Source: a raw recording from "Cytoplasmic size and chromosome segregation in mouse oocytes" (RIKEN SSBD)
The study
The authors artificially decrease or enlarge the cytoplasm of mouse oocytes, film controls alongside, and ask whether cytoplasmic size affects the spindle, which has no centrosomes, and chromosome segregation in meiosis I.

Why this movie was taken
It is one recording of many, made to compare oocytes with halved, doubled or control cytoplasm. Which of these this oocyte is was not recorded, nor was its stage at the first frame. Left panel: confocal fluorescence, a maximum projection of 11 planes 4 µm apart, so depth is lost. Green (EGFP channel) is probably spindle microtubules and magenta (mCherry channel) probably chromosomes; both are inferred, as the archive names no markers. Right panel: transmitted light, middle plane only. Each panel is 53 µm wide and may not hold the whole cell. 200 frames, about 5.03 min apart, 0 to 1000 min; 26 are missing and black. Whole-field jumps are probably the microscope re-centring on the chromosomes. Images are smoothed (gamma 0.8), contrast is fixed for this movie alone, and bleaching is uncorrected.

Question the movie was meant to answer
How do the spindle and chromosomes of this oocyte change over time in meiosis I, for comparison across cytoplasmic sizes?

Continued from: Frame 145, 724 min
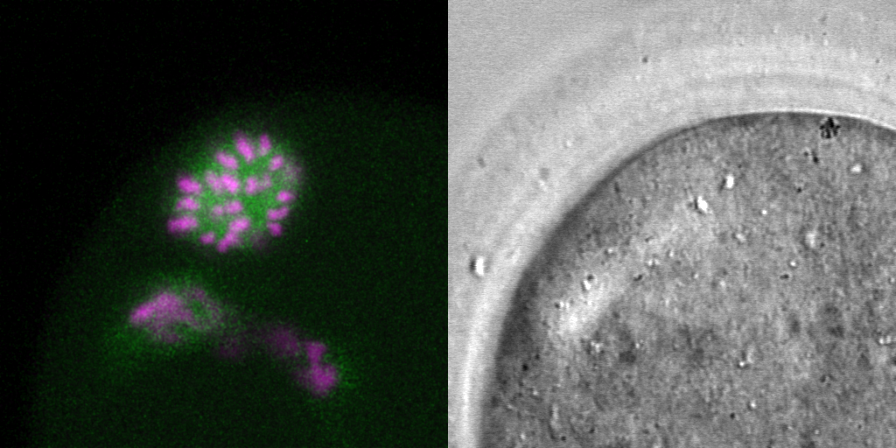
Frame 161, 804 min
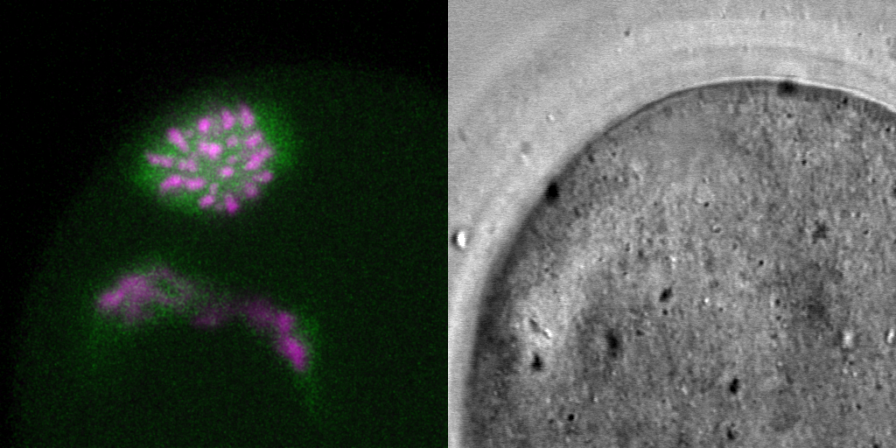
The oocyte is still holding its meiosis II spindle, now for about three hours without sister separation, as expected for metaphase II arrest. About 20 chromosome bodies fill a disc roughly 15 by 13 µm. Microtubules show beyond opposite sides of the disc at 739 min, nearly coincide with it at 764 min, and project again by 804 min. The spindle is therefore probably rocking a little about its end-on view, not growing or shrinking. At 779 min one small body lies about 3 µm outside its neighbours at the rim. It is no longer separate by 789 min, so a dyad or chromosome arm probably strayed briefly while the plate held.

A granule-poor zone matches the spindle at 764 and 789 min, so the spindle still excludes organelles, only a few micrometres from the side cortex.

Most polar-body chromosomes leave the imaged depth from 764 to 789 min and return by 804 min as the same diffuse arch, without a plate or resolved nucleus.

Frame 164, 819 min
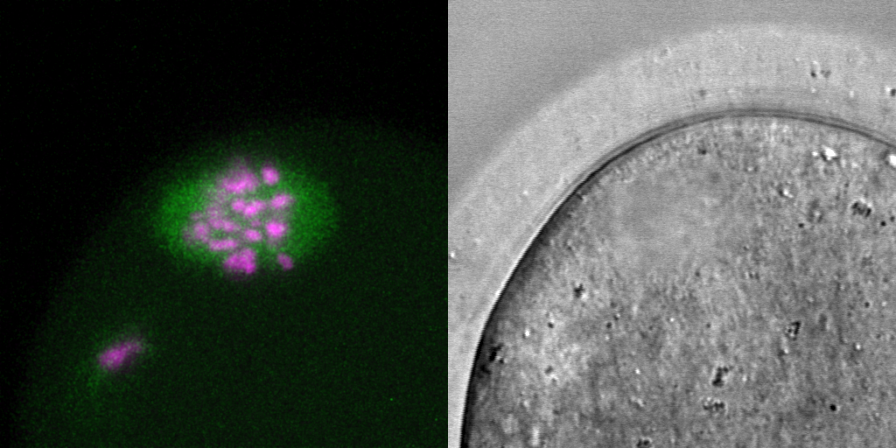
The oocyte's meiosis II spindle has tilted away from its end-on view while its chromosomes remain together, so metaphase II arrest probably continues. At 809 min microtubules form only a modest rim around the chromosome disc, but by 819 min they extend well beyond two opposite sides as an ellipse about 22 µm long. That approaches the 26 µm seen side-on at 583 min, so tilt explains it better than rapid growth, and a matching granule-poor zone shows organelles still excluded.

Only about 14 to 16 chromosome bodies are distinguishable, probably because dyads overlap in the oblique view. They still span about 13 µm along the spindle axis, so some plate loosening is possible, and one body lies about 4 µm from its nearest neighbours at the rim. No two sister sets appear, which argues against anaphase II.

All but one end of the polar-body chromatin disappears after 809 min as focus shifts, again probably leaving the imaged depth.

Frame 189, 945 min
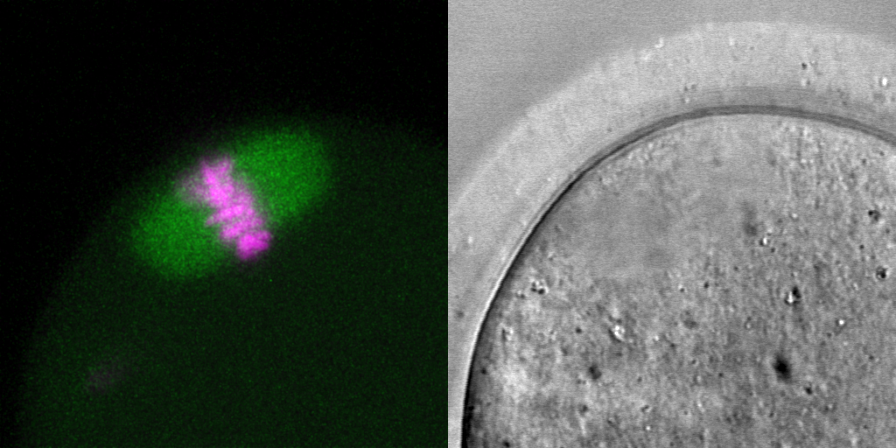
The oocyte is keeping its meiosis II spindle in metaphase while the spindle swivels from end-on to side-on, though small chromosome bodies still stray briefly. A faint body near one pole at 824 min becomes a sharp one, about 2 µm across and 8 to 9 µm from the plate's centre, at 829 min, and none is separate at 834 min. Another stands about 5 µm from the plate's centre toward the same pole at 910 to 915 min and is then lost. These are probably dyads, or possibly single chromatids, that slipped and were brought back, although passing behind the plate could hide one.

By 884 min the axis lies nearly in the image plane, revealing a blunt barrel about 25 µm long, close to the 26 µm seen at 583 min. The polar-body chromatin still forms its familiar arch at 839 min, so the spindle probably turned inside the oocyte. It stays beside the cortex with its axis parallel to it, as is usual in mouse eggs before fertilisation (PMC8448345).

The dyads look like two staggered rows at 839 min, but merge into one plate about 13 µm wide and 4 to 5 µm thick. This was therefore probably an oblique view, not separating sisters, and tilt explains most of the loosening suspected at 819 min. More than five hours of alignment strongly support metaphase II arrest.

The polar-body chromatin almost disappears by 945 min, probably by leaving the imaged depth again.

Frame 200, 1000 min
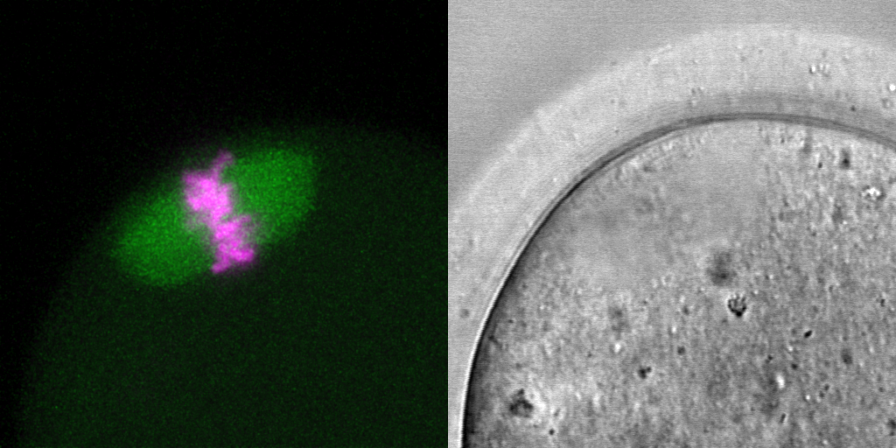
The oocyte holds metaphase II to the end of the movie: its sister chromatids stay together on a spindle about 25 to 27 µm long, lying parallel to the cortex in its granule-poor zone. The plate thickens from about 5 µm to 7 or 8 µm around 975 min, then narrows again by 1000 min, so dyads are probably shifting under balanced kinetochore pulling, with slight tilt also possible. No two sister sets form.

From 955 min a thin strand projects about 3 to 4 µm from the plate's cortical edge toward one pole. Because it stays joined to the plate, it is more likely a chromosome arm or slightly displaced dyad than a separating chromatid.

The polar-body chromatin shows faintly until 980 min, then is lost, probably out of depth.

Overall, envelope breakdown to anaphase I took about 6.9 to 7.0 hours, and metaphase II alignment has lasted over six. Without the cytoplasmic-size label or a certain chromosome count, neither a volume effect nor correct segregation can be judged.

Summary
A mouse oocyte divides its chromosomes without centrosomes, using chromatin and many organising centres to build its spindle. This oocyte began in prophase I and broke down its germinal vesicle between 25 and 30 min. Probable microtubules gathered around condensed chromosomes from about 45 min, then lengthened into a probably bipolar spindle nearly 40 µm long by 146 min. Bivalents moved to the equator between 176 and 266 min. Two strayed (286 min) but rejoined by 332 min, and another strayed at 427 to 437 min. Anaphase I began between 442 and 447 min, probably when APC/C released separase. The spindle then lay nearly parallel to the cortex, with a clear bulge over each chromosome set and a furrow between them. It turned perpendicular by 487 min, one bulge became the polar body and the other collapsed. The retained chromosomes stayed condensed and gathered new microtubules from about 523 to 543 min, forming a bipolar meiosis II spindle by 583 min. It then tilted between side-on and end-on views, with brief strays (779, 829 min), but sisters stayed together to 1000 min, as expected for metaphase II arrest maintained by Emi2.

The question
The movie partly answers it. In this oocyte, a chromatin-centred mass elongates (95 to 156 min), gradually aligns its bivalents with repeated excursions (176 to 437 min), then shortens in projection to about 27 µm (377 min) and separates two sets with no visible laggard (447 to 487 min). Envelope breakdown to anaphase took 6.9 to 7.0 hours. The comparison across sizes is not answered: there is one oocyte here and its treatment is unrecorded. Its edge curvature gives a diameter of about 70 µm, at the lower end of the usual 70 to 80 µm (PMC4728387), while three other oocytes of the set measure about 59, 59 and 78 µm; the cells are cropped, so I would not assign a group. About 20 bodies at 643 min are compatible with correct segregation but do not prove it.

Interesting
1. Anaphase began within about 10 min of the last view of a bivalent well off the plate (437 min), and within 5 min of the first frame without a separate stray (442 min). Other work finds that rare misaligned bivalents do not block meiosis I (PMC3898714), so the checkpoint may barely have waited. Confidence is moderate. Test with one-minute imaging of kinetochores, Mad2 and securin, then chromosome counts.

2. The polar-body chromosomes became a diffuse sheet about 30 µm long among sparse microtubules, with no spindle or nucleus resolved. In a sibling oocyte (L10) they also spread into a long curved row inside a flattened polar body, whereas in another (L21) they stayed a compact clump. Polar-body shape may therefore govern the spreading; the cause is unknown. Test with lamin and DNA-damage markers, tubulin staining and release from the zona.

3. The first spindle reached anaphase parallel to the cortex, raised two bulges, then turned to perpendicular. Whether meiosis I does this, as meiosis II does, or arrives pole-first has been disputed (PMC6168559); this oocyte follows the rotating route, and two siblings look similar. The chromosomes' projected distance from the cortex fell from about 27 µm (10 min) to 14 µm (146 min) and 11 µm (442 min), mostly before and during spindle assembly. Confidence is high for the rotation, lower for the approach, because depth is lost. Test by imaging the whole cell in three dimensions and perturbing actin, RhoA or Cdc42.

